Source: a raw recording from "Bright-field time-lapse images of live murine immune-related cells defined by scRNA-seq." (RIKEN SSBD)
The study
The depositors filmed single live mouse cells without labels, then isolated each with an automated cell picker and profiled it by single-cell RNA sequencing, which gave its type. One set covers three cell lines (T cell, leukemia, hematopoietic progenitor), the other primary blood mononuclear cells (CD4+ T, CD8+ T and B cells).

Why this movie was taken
It is one of many recordings in a collection pairing a cell's appearance over time with its sequencing-defined type; it was not chosen for a particular event. It shows one cell assigned to the leukemia line, imaged in a mixture of the three lines (mixture inferred from the file name). Greyscale bright field, Nikon Ti2-E, 20x objective, one focal plane; brightness is optical contrast and depends on focus, not a reporter. 30 frames, 1 min apart, 0 to 29 min. The 32 x 32 µm crop was enlarged 4x to 400 x 400 pixels (0.08 µm per pixel), with fixed contrast. It appears re-centred on the cell in each frame (inferred), so travel cannot be read. Any other cell in view is of unknown type. No treatment, stimulus or control is recorded; medium, temperature and substrate are unknown.

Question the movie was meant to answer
What do the shape, outline and internal texture of this live cell look like over 29 min, and do they change?

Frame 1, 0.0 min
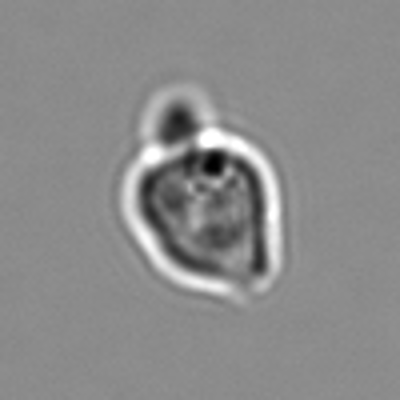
The system is a single living mouse leukemia-line cell, a blood-derived cell whose shape is set by an actomyosin cortex beneath the plasma membrane, pushed outward by cytoplasmic pressure and by actin polymerization. In leukocytes generally, local actin assembly drives protrusions while myosin II contracts the cortex, often at the rear; where the cortex weakens or detaches, pressure can inflate a smooth bleb. The recording asks whether such activity reshapes the outline and interior over 29 min, before sequencing gives the cell its identity.

The cell begins polarized rather than round: its body, about 11–13 µm across, tapers to a blunt corner at one end, and at the other it carries a smooth, rounded lobe about 5 µm wide. The lobe has a fainter edge and no visible granules, which fits a thin, organelle-poor bleb or pseudopod, though a small attached cell or fragment is not excluded by one frame. The continuous, sharp rim suggests an intact membrane. Inside, a dense, highly refractile body and smaller granules cluster just beneath the lobe, probably vesicles, a lipid droplet or a lysosome. The broader mottling beyond them is probably the nucleus, though no nuclear border is clear. Whether the lobe leads or trails cannot yet be told.

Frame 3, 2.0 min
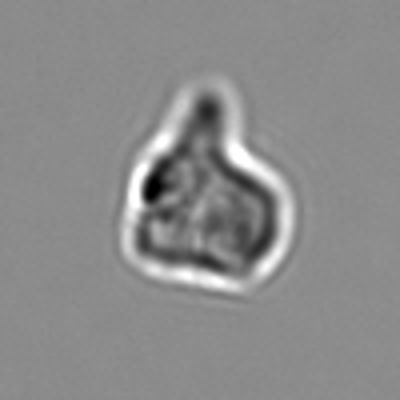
The cell is remodelling its cortex within a minute at a time, so its polarized shape is actively maintained rather than fixed. By 1 min the body has rounded up and the end opposite the lobe has put out several small knobs and a short spike, probably small blebs or actin-rich ruffles. By 2 min these have been withdrawn or absorbed into a broad, flattened edge, while the lobe has become a tapered neck with no boundary separating it from the body. That continuity makes the attached cell or fragment considered earlier less likely. The lobe's persistence beside such short-lived protrusions suggests a contracted, uropod-like rear with the opposite end as the exploring front, but without travel information this remains a guess.

The dense body shifts about 3 µm per minute, from beneath the lobe through mid-cell to the side cortex. Cytoplasmic flow, motor transport or rolling of the whole cell could each explain this. Smoother mottling, probably nucleus, lies on the opposite side.

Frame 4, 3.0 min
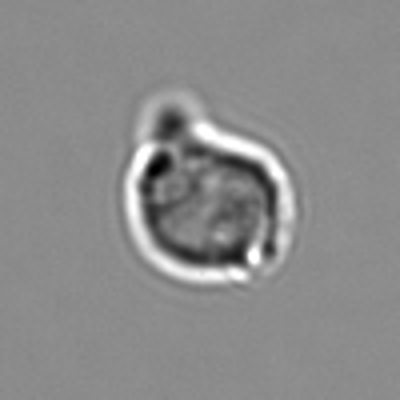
The cell has pulled itself back toward a sphere, probably because cortical tension across the body now outweighs protrusion. The flat edge of 2 min has become a smooth curve, and the long tapered neck is now a short knob about 4 µm wide on a constricted base. Actomyosin contraction at that base could produce the pinch, and the continuing connection still favours a cell-derived lobe. Its softer focus means that some of the shortening could be tilt out of plane.

At the opposite corner the cortex is active again: a thin crescent lies outside the body's edge and ends in a small tip beside a bright, refractile spot. This is probably a shallow bleb or membrane fold.

The dense body is again next to the lobe's base, about 3.5 µm from the lobe's centre instead of 7–8 µm. That changing distance argues against rigid rolling alone; cell deformation or internal transport must contribute. A rounded compartment beside it is possibly a vacuole.

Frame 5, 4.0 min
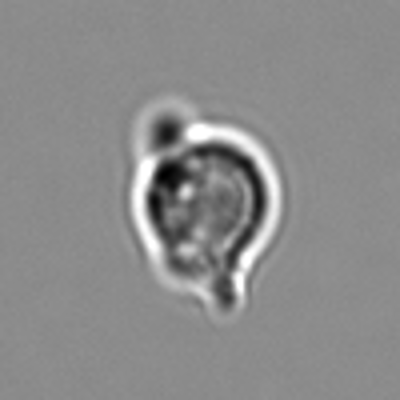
The cell has pushed out a second protrusion opposite the old lobe, turning its near-round body into a pear with activity at both poles. A blunt finger, about 3 µm wide and 4 µm long, now stands at the corner where the crescent ended at 3 min, so that crescent was probably its precursor. Beside it the edge bulges and its rim softens, while the body narrows. Cortical contraction driving cytoplasm into a weak spot could produce this, but actin-driven extension or a tilt of the cell fits too.

The lobe persists, still about 3.5 µm from the dense body, which now looks broader and less compact. A pale line crosses the lobe's base: a tighter neck could explain it, but it reopens the possibility of an attached fragment.

A thin arc inside the smooth-rimmed side, enclosing finer mottling, is probably the nuclear edge, though an optical fringe could mimic it. Granules occupy the other side, suggesting an off-centre nucleus.

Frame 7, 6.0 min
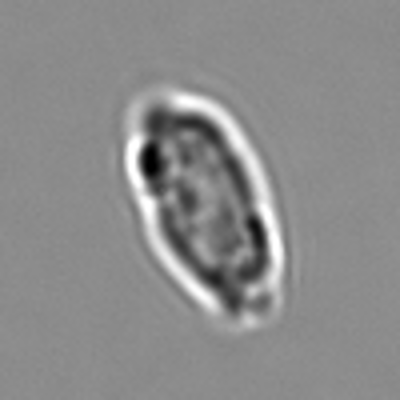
The cell has stretched into an elongated form, about 17–18 µm long and 7–9 µm wide, roughly twice as long as broad. Narrowing along with lengthening fits redistribution of cytoplasm rather than growth: the cortex probably squeezes the flanks while the ends extend, as in polarized leukocytes generally, although tilting could contribute.

The change goes through an irregular intermediate. At 5 min the finger is replaced by a broad, rounded end, a waist indents one flank, and a thin spike projects from the other. The spike may be a new protrusion or the finger displaced by rolling. By 6 min it is gone, and the far end carries a small forked tip, probably fresh blebs or ruffles.

The old lobe lengthens on a narrow neck at 5 min, then merges into the cell's contour. This weakens the attached-fragment idea reopened at 4 min, although overlap could mimic fusion. The dense body stays beside it, compact again, while a second dense patch lies along the opposite cortex. The presumed nuclear arc is no longer clear; the central mottling now follows the long axis, so the nucleus may be deforming too.

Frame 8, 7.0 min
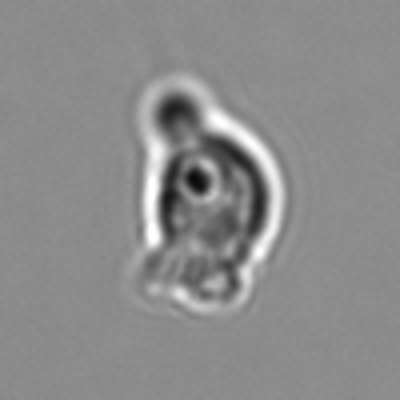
The cell now has two differently built ends, which strengthens the earlier guess of a ruffling front opposite a uropod-like rear, though travel still cannot be read. The end that carried a small forked tip at 6 min has spread into an irregular apron about 8 µm wide, with fine ribs on one side and a looped rim on the other. The ribs and loop fit actin-rich folds or ruffles better than one smooth, pressure-driven bleb, but clustered blebs remain possible.

The main body has shortened to about 10 µm, while overall length stays near 17 µm, so cytoplasm and membrane have probably been redistributed into the two ends. The old lobe stands out again as a rounded knob on a paler neck; its merger at 6 min was therefore temporary, or only overlap.

The dense body has left the side cortex for the interior, now about 5.5 µm from the lobe's centre, again requiring deformation or internal transport. The bright ring around it could be a vacuole or an optical fringe.

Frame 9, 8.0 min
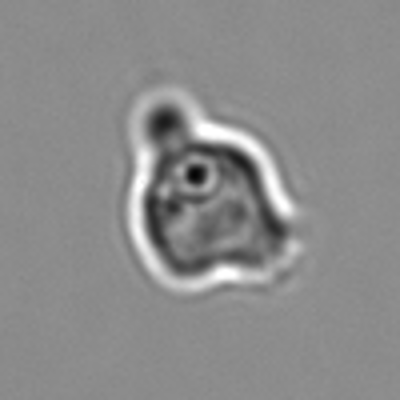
The cell has taken back its broad ruffled apron and now concentrates protrusion at one corner, so the active end is redirected within a minute. The ribs and loop of 7 min are gone. In their place the far edge is indented between a smooth, rounded shoulder and a tapering corner, where the rim breaks up into a faint, thin fringe, probably a small ruffle or thin sheet. Overall length falls from about 17 to 14–15 µm while the body broadens to about 11 µm, which fits apron membrane and cytoplasm being drawn back into the body, probably by actin disassembly and cortical contraction. Rolling could also have changed which side is seen.

The lobe keeps its knob and pale neck, so the uropod-like end outlasts the opposite one again. The dense body remains about 5 µm from the lobe's centre, and its ring now has a dark outer border. That leaves a vacuole possible, but concentric optical fringes fit equally well. A smaller granule is now distinct beside it.

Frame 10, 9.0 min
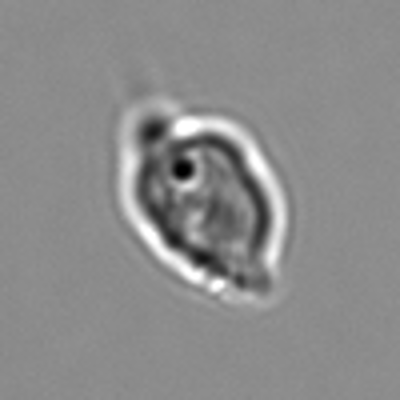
The cell has drawn its far edge into a spindle, probably by contracting its flanks and extending one end again. The far-edge notch and rounded shoulder of 8 min are gone. Both flanks now converge on a small, pale, blunt tip, the body has narrowed from about 10.5 to 9 µm, and overall length has risen from about 15.5 to 17 µm. Dark patches and a bright bead line the flank next to the tip, which fits membrane folded or blebbing as the shoulder was pulled in, though rolling could also have brought a rougher side into view.

The lobe sits closer to the body, its centre about 4 µm from the dense body instead of 5, so the neck has probably shortened. Beyond it a faint strand extends about 3 µm straight out from the lobe's tip. It crosses the cell's concentric optical fringes rather than running along them, and fainter traces lie in the same place at 7 and 8 min. A retraction fibre or membrane tether explains this better than a fringe, and it supports the uropod reading without proving it.

The dense body's closed ring is now a partial crescent, which weakens the vacuole idea and favours optical fringes around a refractile granule.

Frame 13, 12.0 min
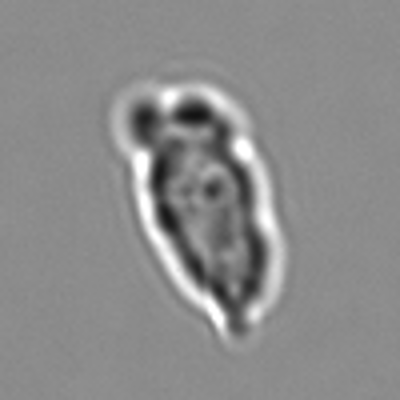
The cell first compacts slightly, then stretches to its longest form so far, and the old lobe's end becomes the broad one. By 10 min it withdraws the blunt far tip into a rounded edge with a sharp corner, shortening from about 17 to 16 µm, while the lobe broadens into the body; a small tip reappears at 11 min. The fast phase follows: by 12 min the cell is about 20 µm long, its flanks tapering to a narrow tail, while a wide cap swells beside the lobe above a shallow waist. Flank contraction pushing cytoplasm into weakly supported cortex could inflate such a cap, though actin-driven extension or rolling also fits.

This broad-cap, narrow-tail shape weakens the earlier uropod reading of the lobe. The faint strand beyond the lobe is still traceable at 10 and 11 min and is lost at 12 min, when that end swells. It may have been drawn in, detached or left focus.

The dense body keeps a closed ring at 10 min, reaches the cortex beside the lobe at 11 min and probably lies in the cap at 12 min, although the dark patch could be the cap's own refraction and the mid-cell spot the body out of focus. A rounded 3 µm patch, clear only at 10 min, could be a nucleolus or a vacuole.

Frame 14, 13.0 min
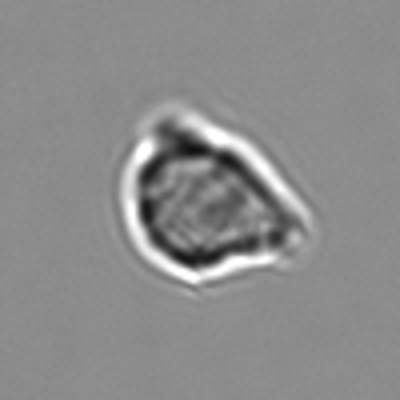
The cell snaps back from its elongated shape within one minute, probably because cortical actomyosin contraction draws both ends into the body. It shortens from about 20 to 15 µm. The wide cap has collapsed to a small, soft-edged knob, and the long taper is now a short, off-axis corner with a bead-like granule near its tip. The body widens only slightly, so its outlined area falls by about a sixth; thickening or tilting out of plane explains this more readily than volume loss. If the knob is what remains of the cap and old lobe, the swelling was transient, consistent with a retracting bleb, but rolling could have swapped which surfaces are seen.

A new angular kink on the flank may be a membrane fold or a local cortical attachment.

The dense body can no longer be identified: it may lie in the dark patch beneath the knob, in the corner, or out of focus. Finer mottling now fills mid-cell, probably the nucleus, though its parallel stripes may be optical fringes.

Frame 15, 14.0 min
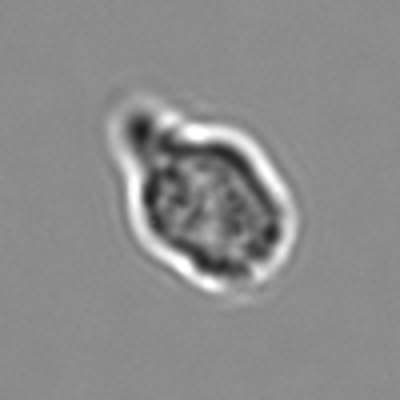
The cell has exchanged protrusion between its ends: the knob re-extends as the opposite corner is drawn in. Flank contraction may be pushing cytoplasm into the knob through its weakly supported cortex, though tilt or rolling could contribute. The soft knob of 13 min now stands out on a broad base, with a shallow concavity on each side, so the whole cell reaches about 16 µm. The beaded corner has become a wide, rounded end, and the flank kink has flattened, so that kink was not a lasting attachment. The knob's return revives the uropod-like reading that the cap had weakened, without showing which end leads.

A compact dark spot, about 2 µm wide, sits in the knob. The knob had the same dark centre from 7 to 9 min, when the dense body was plainly separate in the main body, so the spot is probably the knob's own refraction. The dense body itself is still not identifiable. Two patches beneath the rounded end could be the corner's granules drawn inward. Mid-cell texture is now coarse and speckled, and the loss of the parallel stripes supports optical fringes rather than a nuclear structure.

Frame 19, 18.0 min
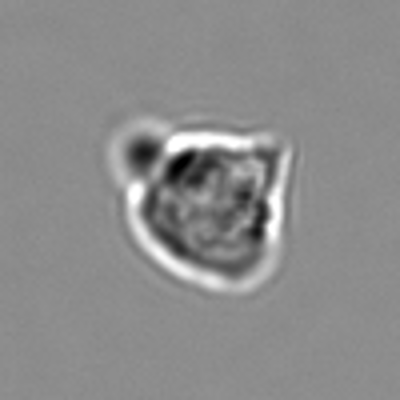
The cell repeats its ruffle cycle opposite the knob, which strengthens the case for stable polarity, though not for which end leads. At 15 min the far end is broad and smooth; at 16 min it carries small blebs or folds; by 17 min it has burst into a lobed, speckled apron about 9–10 µm wide, as at 7 min and like the smaller knobs and spike at 1 min, probably actin-rich ruffles or clustered blebs. The knob meanwhile stretches on a tapered neck. Within the next minute the cell shortens from about 18 to 14 µm, leaving a smooth curve there and a sharp corner on one flank. Taut, folded membrane or redirected protrusion could form that corner, as could rolling about the long axis.

A dense patch reappears beside the knob's base from 15 min onward, while the knob keeps its own dark spot. The dense body has therefore probably returned to focus close to the knob, about 3–4.5 µm from its centre. A rounded mid-cell compartment, clearest at 17 min, is possibly part of the nucleus.

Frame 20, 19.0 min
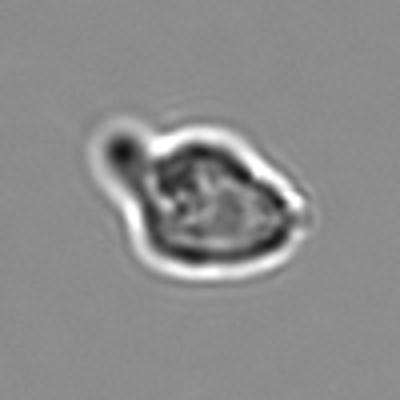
The cell lengthens again after its retraction, probably because contracting flanks press cytoplasm toward both ends. It grows from about 14 to 16 µm while the body narrows from about 11 to 9 µm, so redistribution explains this better than growth, though tilt may contribute. The sharp flank corner is gone, and the body now tapers to a blunt end with a faint tip 1–2 µm across, probably a small bleb or early ruffle. The corner may have swung into this end, by rolling or cortical flow, or been withdrawn and replaced.

The pale line that cut off the knob at 18 min has opened into a continuous neck along one flank, which again favours a cell-derived lobe.

The dense patch now lies about 4.5 µm from the knob's centre instead of 3 and looks looser, more like a granule cluster than one body, although focus could soften it. Beside it, a smooth oval mid-cell is possibly part of the nucleus, and the granules stay on the knob side.

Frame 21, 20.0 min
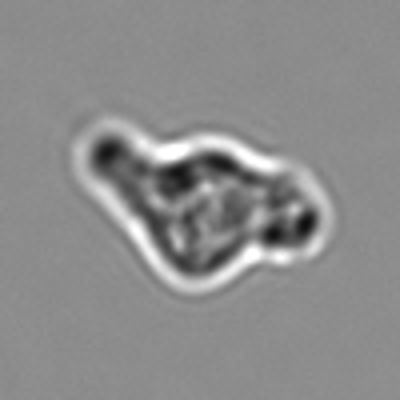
The cell extends both ends at once, and the far tip seen at 19 min has grown within one minute into a cap about 5 µm wide and 4–5 µm long, so that tip was probably its precursor. Dark patches and a bright spot inside the cap fit clustered blebs or folded ruffles better than a single smooth bleb. Notches on both flanks mark its base, where a contracting cortex may be squeezing cytoplasm outward, though local actin assembly could also drive the growth.

This is the fourth such burst at this end, after 1, 7 and 17 min, so the site recurs but the timing is irregular. Meanwhile the knob's neck lengthens, the whole cell grows from about 16 to 19 µm, and one flank bulges into a blunt corner. Redistribution or rolling could produce that corner.

The dense patch is compact again, so its looser look at 19 min was probably focus or orientation. The smooth oval stays mid-cell, behind the cap's base, as expected for part of a bulky nucleus.

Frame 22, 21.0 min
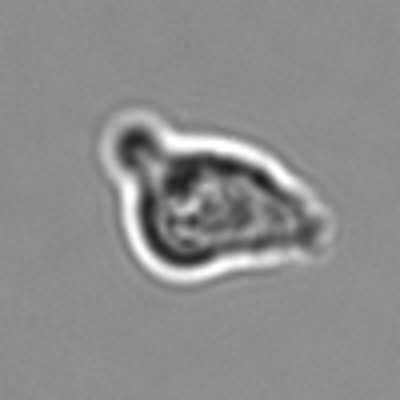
The cell takes its cap back within a minute of its full extension, as it did after the bursts at 7 and 17 min, so these protrusions are short-lived rather than stabilised by lasting adhesion. The 5 µm cap has shrunk to a ragged tip about 2–3 µm wide. The notches at its base are gone, and the flanks now converge smoothly on it. Loss of actin support with cortical contraction could empty the cap into the body; rolling or tilt could narrow its outline too.

The opposite flank's blunt corner has rounded into a smooth bulge, leaving a teardrop widest near the knob. This fits cytoplasm moving away from the cap. The knob's neck shortens, bringing its centre from about 6 to 4.7 µm from the dense patch, and overall length falls from about 19 to 18 µm. A pale strip running into the knob again supports continuity with the body.

The smooth oval stays mid-cell through this reshaping, consistent with part of a nucleus. Thin arcs inside the rounded flank may be only optical fringes.

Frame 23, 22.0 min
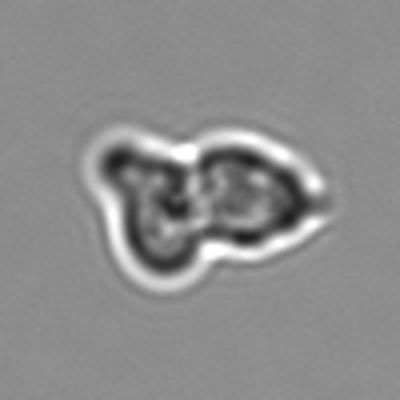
The cell pinches itself into two connected compartments within a minute, probably because a band of cortical actomyosin contracts around its middle. The smooth teardrop of 21 min now has notches on both flanks, leaving a waist about 5–6 µm across, while overall length stays near 18 µm. Cytoplasm squeezed from the waist could have swollen the rounded flank into the broad, smooth lobe now beside the knob, though rolling could also expose it. A cleavage furrow is possible but less likely, since similar indentations came and went at 5 and 12 min and no separating chromosomes can be identified.

The knob's narrow neck has widened into the body, the strongest evidence yet that it belongs to this cell. The dense patch has moved inward to the waist, about 6 µm from the knob's centre, but remains on the knob side. The smoother mottling fills the other compartment, as if the nucleus sits there. In migrating lymphocytes generally, many organelles lie behind the nucleus, so this arrangement favours the knob as rear, without proving it. The ragged far tip has shrunk to a faint, narrow tail.

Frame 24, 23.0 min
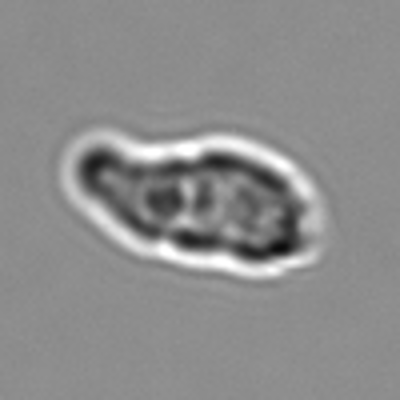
The cell releases its waist within a minute, probably because the cortical band relaxes and lets cytoplasm flow back between the two compartments. The middle widens from 5–6 to about 7 µm, leaving only shallow dents on the flanks, so a cleavage furrow is now still less likely. The broad side lobe has gone and the knob tapers smoothly out of the body. The lobe was therefore a transient bulge, its contents probably drawn into the main axis, although rolling could hide it. Overall length stays near 18 µm.

The far end has opened from a narrow tail into a blunt, irregular edge with a faint fringe about 3–4 µm wide, possibly the start of another ruffle.

The dense patch remains about 6 µm from the knob's centre, now looking rounder and paler-rimmed, perhaps through focus. A smaller dark spot lies across a pale strip at the former waist, in roughly the same arrangement as before. Finer mottling still fills the far compartment, so the off-centre presumed nucleus outlasts the pinch.

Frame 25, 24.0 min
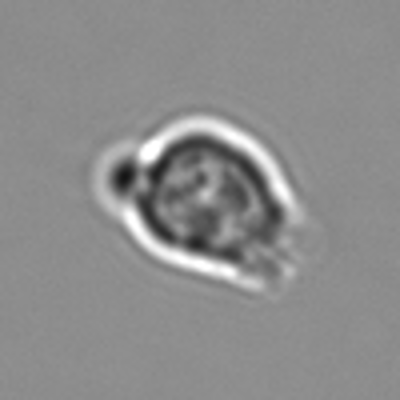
The cell rounds up its body within a minute while keeping both poles active, probably because cortical tension draws cytoplasm out of the tapered ends into the middle. The dents left from the waist have vanished and the body widens from about 7 to 9.5 µm, while overall length falls by 2–4 µm to about 16 µm. This full reversal makes a cleavage furrow very unlikely.

The faint fringe of 23 min has become a ribbed, open-edged apron about 5–6 µm wide, so it was probably the start of this fifth burst at the far end, after 1, 7, 17 and 20 min. Its fine, pale ribs suggest thin, actin-rich folds more than smooth blebs. The knob, meanwhile, is pinched off behind a pale line, as at 18 min; that line has reopened before, so it probably marks a narrow neck.

The dense patch can no longer be singled out among several dark spots, so its contents may have dispersed, rotated or left focus. An arc under the smooth flank could be the nuclear edge, as at 4 min, or a fringe.

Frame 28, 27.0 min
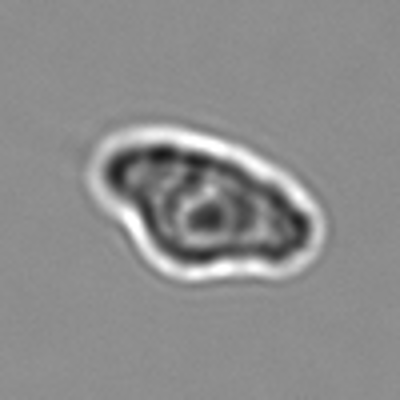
The cell now fills both ends with cytoplasm instead of ruffling one and pinching off the other, probably because tension over the body pushes its contents outward while the knob's neck relaxes. The ribbed apron collapses into a creased, taut edge by 25 min. By 26 min the far end is a blunt extension about 5 µm wide, and by 27 min a smooth, rounded lobe. The smooth rim fits pressure-driven filling better than ruffling, although rolling could hide folds.

The knob merges more gradually: its neck is open by 26 min and about 5 µm wide at 27 min, with mottled contents running into it. This further strengthens the case that it belongs to this cell. The cell lengthens from about 16 to 17.5 µm while the body narrows only slightly, by about half a micrometre, so the ends may be filling partly by a change of tilt. A faint strand is traceable beyond the knob's tip at 26 and 27 min, pointing straight away from the body, as at 9 min.

A dense spot on the knob side at 25 min, about 6 µm from the knob's centre, lies mid-cell, more than 8 µm away, by 27 min, ringed by pale and dark bands. A nucleolus inside the nucleus, or the returning dense body with optical fringes, could explain it; the former would place the nucleus more centrally than I suggested at 22–23 min.

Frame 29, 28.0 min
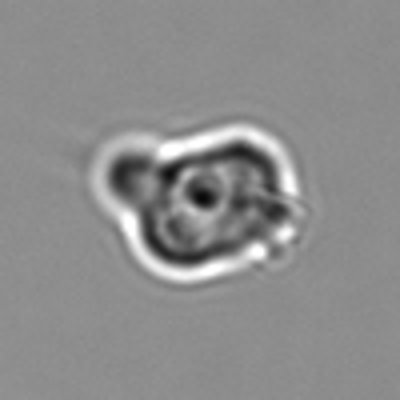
The cell reverses the filling of its ends within a minute, probably because cortical tension returns cytoplasm to the middle while the knob's neck constricts again. The body widens from about 9 to 10–11 µm as overall length falls from about 17.5 to 16 µm. The knob stands out again, 4–5 µm wide and soft-edged, still joined to the body by a short, open neck. The faint strand beyond its tip is now clearer, about 3–4 µm long, as would fit a retraction fibre or membrane tether exposed while the knob is drawn in.

The smooth far lobe is now a ragged edge about 5 µm wide, with beads and a fine pale line running back over the body. These are probably small blebs and a membrane fold: either slack membrane crumpling as the lobe empties, or a fresh ruffle, which would be the sixth burst at this end. A blunt flank corner recalls 18 min, though rolling could expose it.

The dense spot sharpens off-centre within a rounded, pale-rimmed profile about 4 µm across. That seems small for a whole nucleus and favours a granule or vacuole over the nucleolus suggested at 27 min, but fringes could still form the ring.

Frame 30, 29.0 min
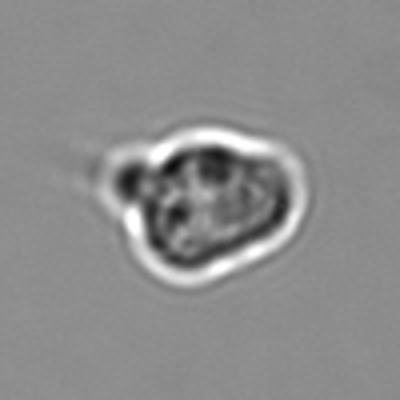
The cell smooths its far end again within a minute, probably because cytoplasm refills the crumpled edge as the knob empties. The beads and pale fold of 28 min are gone, replaced by a rounded lobe about 6 µm wide with a soft rim, and the blunt flank corner has relaxed into a broad bulge. Fresh filling fits better than a growing ruffle, though rolling could hide the folds. The knob shrinks to about 3–4 µm, and the strand seen beyond it at 28 min is still there, 3–4 µm long and more distinct. It leaves from the same pole as at 9 min although the knob has since turned by roughly 40°, so it moves with the knob. That favours a retraction fibre or tether on a uropod-like rear over an optical fringe.

The ringed profile has vanished. The dense spot may now be a dark patch under the bulging flank, about 3.5 µm from its last place, or a smaller one on the other side, about 2.5 µm away; losing its ring so fast favours optical fringes over the vacuole suggested at 28 min. Finer mottling fills the far half, possibly nucleus.

Over 29 min the cell repeatedly changed shape yet kept its knob, and its sharp rim broke up only where the far end ruffled, fitting a living, persistently polarized cell.

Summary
This leukemia-line cell holds one persistent polarity while its shape turns over within about a minute. A contractile actomyosin cortex probably squeezes cytoplasm between the ends, with actin assembly adding folds and ruffles; neither was labelled. One pole carries a knob that recurs throughout, though it shrinks, stretches or merges into the body (6, 13, 23 and 26–27 min). The opposite pole bursts repeatedly into ruffles or clustered blebs (1, 7, 17, 20 and 24 min, and a smaller one at 28 min), each largely withdrawn or reshaped within a minute. Between bursts the cell alternates between compact forms about 14–15 µm long (3, 13, 18 and 29 min) and stretched forms of about 17–20 µm (6, 12, 20–23 and 27 min), longest at 12 min. At 22 min a waist divided the body, then relaxed by 24 min, so division is very unlikely. Granules often lay nearer the knob and finer mottling, possibly nucleus, farther away. The knob resembles a uropod with a faint strand trailing from it, but without travel neither front nor rear is established.

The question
The cell is irregular and polarized, with a sharp refractile rim that breaks up only where it ruffles, a knob at one pole and a granular, mottled interior. All three features change. The outline goes from a tapered body with a lobe (0 min) to a ruffled end (7 min), a compact body (13 min), a pinched form (22 min) and a rounded body with a small knob (29 min). The movie answers clearly for outline and only partly for texture: the dense body and mottling shift, but focus, rolling and optical fringes limit identification of organelles. Three other leukemia-line cells from the same collection also change shape from minute to minute, with a blunt lobe at one pole and ruffles or spikes elsewhere, whereas two T-line cells stay near-round, one with a small tail. The behaviour is therefore not peculiar to this cell, but so few cells cannot show that it marks the line.

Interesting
1. The polarity axis turns in the image plane: the knob swings through about 55° between 7 and 29 min while still opposing the active end. This could be steering or passive rotation in the medium. The turn is fairly certain, its cause is not. Uncropped tracking beside inert beads would separate them.

2. The knob outlasts the opposite protrusions, and a faint strand leaves its tip at 7–11, 14–15, 17, 19–20 and 26–29 min, clearest at 9 and 28–29 min. It runs straight outward across the optical fringes and turns with the knob, so a retraction fibre or membrane tether on a uropod is the better reading. Confidence is moderate for both knob and strand; the strand's attachment is unseen. Live F-actin and myosin II labels, CD44 staining and migration tracking would test this.

3. Bursts at the far end recur after 6, 10, 3, 4 and 4 min, suggesting an excitable but irregular cortical site. Confidence in recurrence is good, but six events sampled once a minute cannot establish a rhythm. Imaging every few seconds in 3D, with Arp2/3 or myosin II inhibition, would distinguish ruffles from pressure-driven blebs.

